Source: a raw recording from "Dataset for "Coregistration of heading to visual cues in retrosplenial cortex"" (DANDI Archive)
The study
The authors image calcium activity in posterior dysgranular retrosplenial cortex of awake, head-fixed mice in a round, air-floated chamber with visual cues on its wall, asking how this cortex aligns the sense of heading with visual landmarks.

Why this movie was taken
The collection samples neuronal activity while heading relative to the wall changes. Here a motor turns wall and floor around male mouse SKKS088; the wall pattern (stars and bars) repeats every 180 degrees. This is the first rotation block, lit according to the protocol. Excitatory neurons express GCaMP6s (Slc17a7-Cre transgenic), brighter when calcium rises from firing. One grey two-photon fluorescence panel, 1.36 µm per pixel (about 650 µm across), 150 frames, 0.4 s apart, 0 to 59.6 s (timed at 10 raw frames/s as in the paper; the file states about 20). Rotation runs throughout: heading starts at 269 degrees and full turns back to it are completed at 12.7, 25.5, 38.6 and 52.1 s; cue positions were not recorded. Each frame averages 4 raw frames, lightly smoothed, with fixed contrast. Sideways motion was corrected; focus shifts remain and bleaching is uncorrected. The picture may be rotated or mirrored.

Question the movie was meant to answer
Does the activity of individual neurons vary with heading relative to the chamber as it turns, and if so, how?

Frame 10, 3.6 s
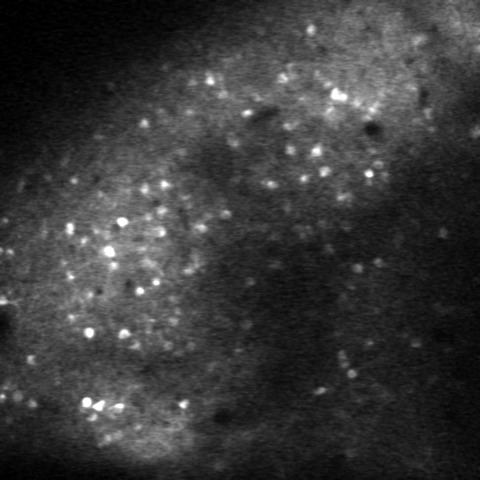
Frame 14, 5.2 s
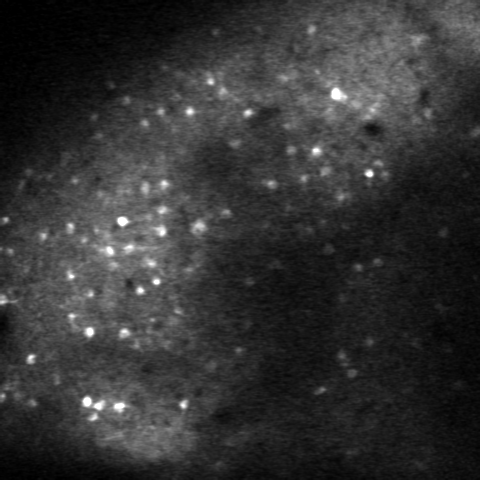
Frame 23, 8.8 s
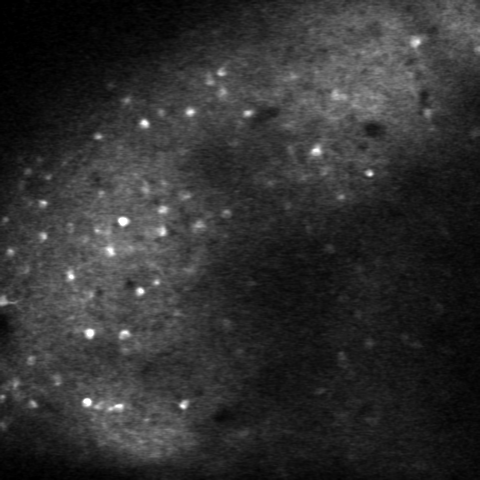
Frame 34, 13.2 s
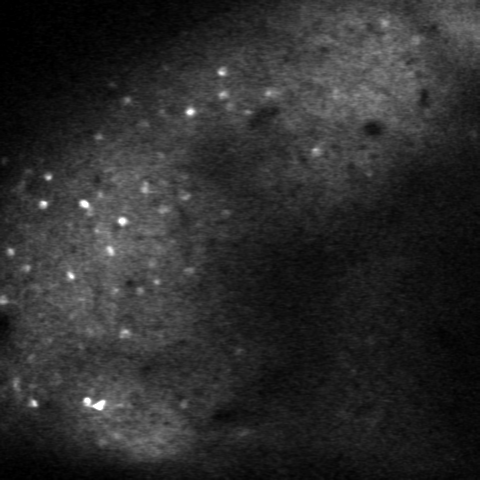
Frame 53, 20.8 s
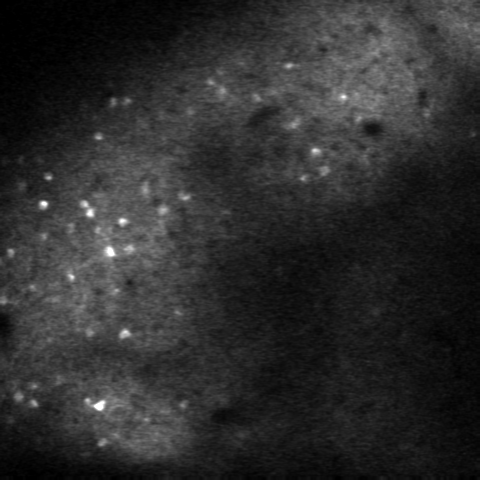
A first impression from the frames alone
The forked process and its soma light up at most half-turns, including one that the main ensemble skips. The notes treat these as separate dendritic events. Put together, the soma and process are bright near 3.2-3.6, 10.0, 15.2, 22.0, 30.4, 42.4 and 50.0-51.6 s, and dim at 13.2, 18.4-20.8, 27.2, 34.0-37.2 and 47.6 s. The headings are about 0.27, 0.77, 1.2, 1.7, 2.35, 3.25 and 3.85 turns, close to half-turn spacing, with misses near 36 and 57 s. The response at 15.2 s comes while several ensemble cells are silent, so the shared waves alone do not explain it. If real, this is a longer half-turn series than the outer-edge cell named in the summary. It often lags the wave slightly, as a different preferred heading or slow clearance could cause.

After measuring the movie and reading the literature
One neuron flashes roughly every half turn
A nerve cell at the picture's edge and its forked branch brighten together seven times in a minute, roughly but not exactly once per half turn of a chamber whose pattern repeats every half turn, and the data cannot separate a response to the wall from a group rhythm with nearly the same period.

First, what failed. At an exact half turn this cell does not pass the trial shuffle (p 0.10-0.14). A recording of the same field with fixed logged heading, which I had used as a negative control, turned out to hold a 7.1-s rhythm. No light-off or later block could be tested.

What is seen is simple. A soma cut by the left border sends out one process that forks. In 7 of 7 events, starting at 2.4, 8.4, 14.4, 21.2, 30.0, 41.2 and 49.2 s, both brighten within the same 0.4-s frame, with r = 0.91. Residual motion is below 0.7 pixel and unrelated. This is best read as one neuron whose bursts fill soma and dendrite, which is ordinary; strong coupling is reported in V1.

The half-turn series is only approximate. Three of 6 intervals are near half a turn, then the spacing stretches, and the half turns near 36 and 57 s lack a clear event. Onset tests give p 0.06-0.28, and the soma's strongest frequency is 1.4 per turn, not 2. Scanning periods shows why: the target and 20-24% of 250 active cells prefer 0.51-0.53 turn, against 15% at exactly 0.50 and 1-3% well away. At 0.52 the target reaches p 0.004-0.007, but that is the best of 12 periods. A clock of 6.7 s fits the cells as well as heading does.

Two causes fit. The cell may respond to a wall that repeats every 180 degrees, with slight phase slip or a timing mismatch. Or this field may have its own rhythm near 7 s: the fixed-heading recording shows it in 22.5% of 200 cells, mostly as shared activity. If that chamber was in fact turning unlogged, the first cause regains ground. Four other rotating movies show neither a half-turn excess nor this rhythm.

Following the ensemble is a serious rival. Six of 7 onsets lie within 1.2 s of a population wave (p 0.014). The reader's point that one event is skipped by the ensemble holds, for 1 of 7 events: at 14.4 s only 2.9% of cells rise. One of 7 waves is nearly skipped by the cell. Half-turn phase is somewhat tighter than wave-following alone predicts (p 0.044).

The source paper built this wall to find twofold responses and reports bimodal landmark and alignment cells in RSC; rats have them too. Little is new: one possible example, its cause undecided.

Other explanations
1. Network rhythm or shared waves unrelated to the wall (about 40%). For: 6 of 7 onsets are within 1.2 s of a population onset, 5 of 7 within 0.8 s, circular-shift p 0.014; a 7.1-s rhythm with fixed logged heading, mostly shared, since regression of the population mean cuts it from 22.5% to 6.5%; the preferred period here is not exactly 0.50 turn; a time axis (25.6% at 6.7 s) fits as well as a heading axis (22% at 0.52); 5 of the 8 cells best correlated with the target are not half-turn reliable (p 0.22-0.93). Against: 1 of 7 events (14.4 s) comes when only 2.9% of cells rise, 1 of 7 waves (35.2 s) is nearly skipped, trace correlation with the population is -0.07 and 0.14; half-turn phase is tighter than a wave-conditional null (p 0.044); no similar rhythm in four other movies, including the same mouse in another field.

2. Chance spacing of bursts in a hand-picked cell (about 17%). For: 1.9-3.5% of cells have as large a half-turn component, nonsignificant onset tests. Against: p 0.004-0.007 at 0.52 turn, but best of 12 periods.

3. Motion, edge, focus or bleaching (under 3%): see checks.

4. Constant lag behind the wave: not established. Lags to the nearest wave peak are 1.2, 0.8, 0.4, 0 and 0.4 s, and -0.4 s for the 49.2-s event.

5. Separate dendritic spikes: 0 of 7 events; untested below 0.4 s.

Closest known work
Nearest: PMC10082791 (opened in passages): same data; bimodal landmark and alignment cells under a two-fold wall. What is left as new is only a single-cell example with its process, which is not a new kind of result.
PMC9761682 (opened in passages): 48 of 575 rat RSC cells bidirectional in a two-fold space; differs in free movement, two compartments, electrodes.
PMC11399390 (opened in passages): RSC head-direction cells become bidirectional when a cue is duplicated opposite; freely moving rats.
PMC6974354 (opened in passages): GCaMP6s soma, trunk and tuft strongly coupled in V1 layer 5; same coupling, different area and compartments.
PMC6055052 (search abstract only): model of RSC bidirectional cells.

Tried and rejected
Withdrawn: my first reading of rec_16005620 as a negative control. It looked empty at 0.50 turn (0.9%) only because its period is 0.54 on that scale. The cell's drop from 7 events to 1 there is also not specific: of 31 cells with at least 5 events here, 26 had 0 or 1 there, mean 0.65, and mean events per cell fell from 1.18 to 0.28 with cells chosen in this movie.
Also rejected: whole-trace circular shift, useless for uniform rotation; one script out of memory; matching rec_16005625 (r 0.08); registration shift; soma glare as sole source of the process signal.
Processing: averaging 4 frames hides lags under 0.4 s; smoothing and the central crop cut the soma and can add glare to the process; rigid registration and fixed contrast cannot easily create seven resolved soma-and-fork events. The 60-s excerpt (9 half turns, of 195 s recorded at the stated timing) is short enough to make a chance or drifting series look locked. A frame-clock error shared with the heading log would not change phase; an error between them would.

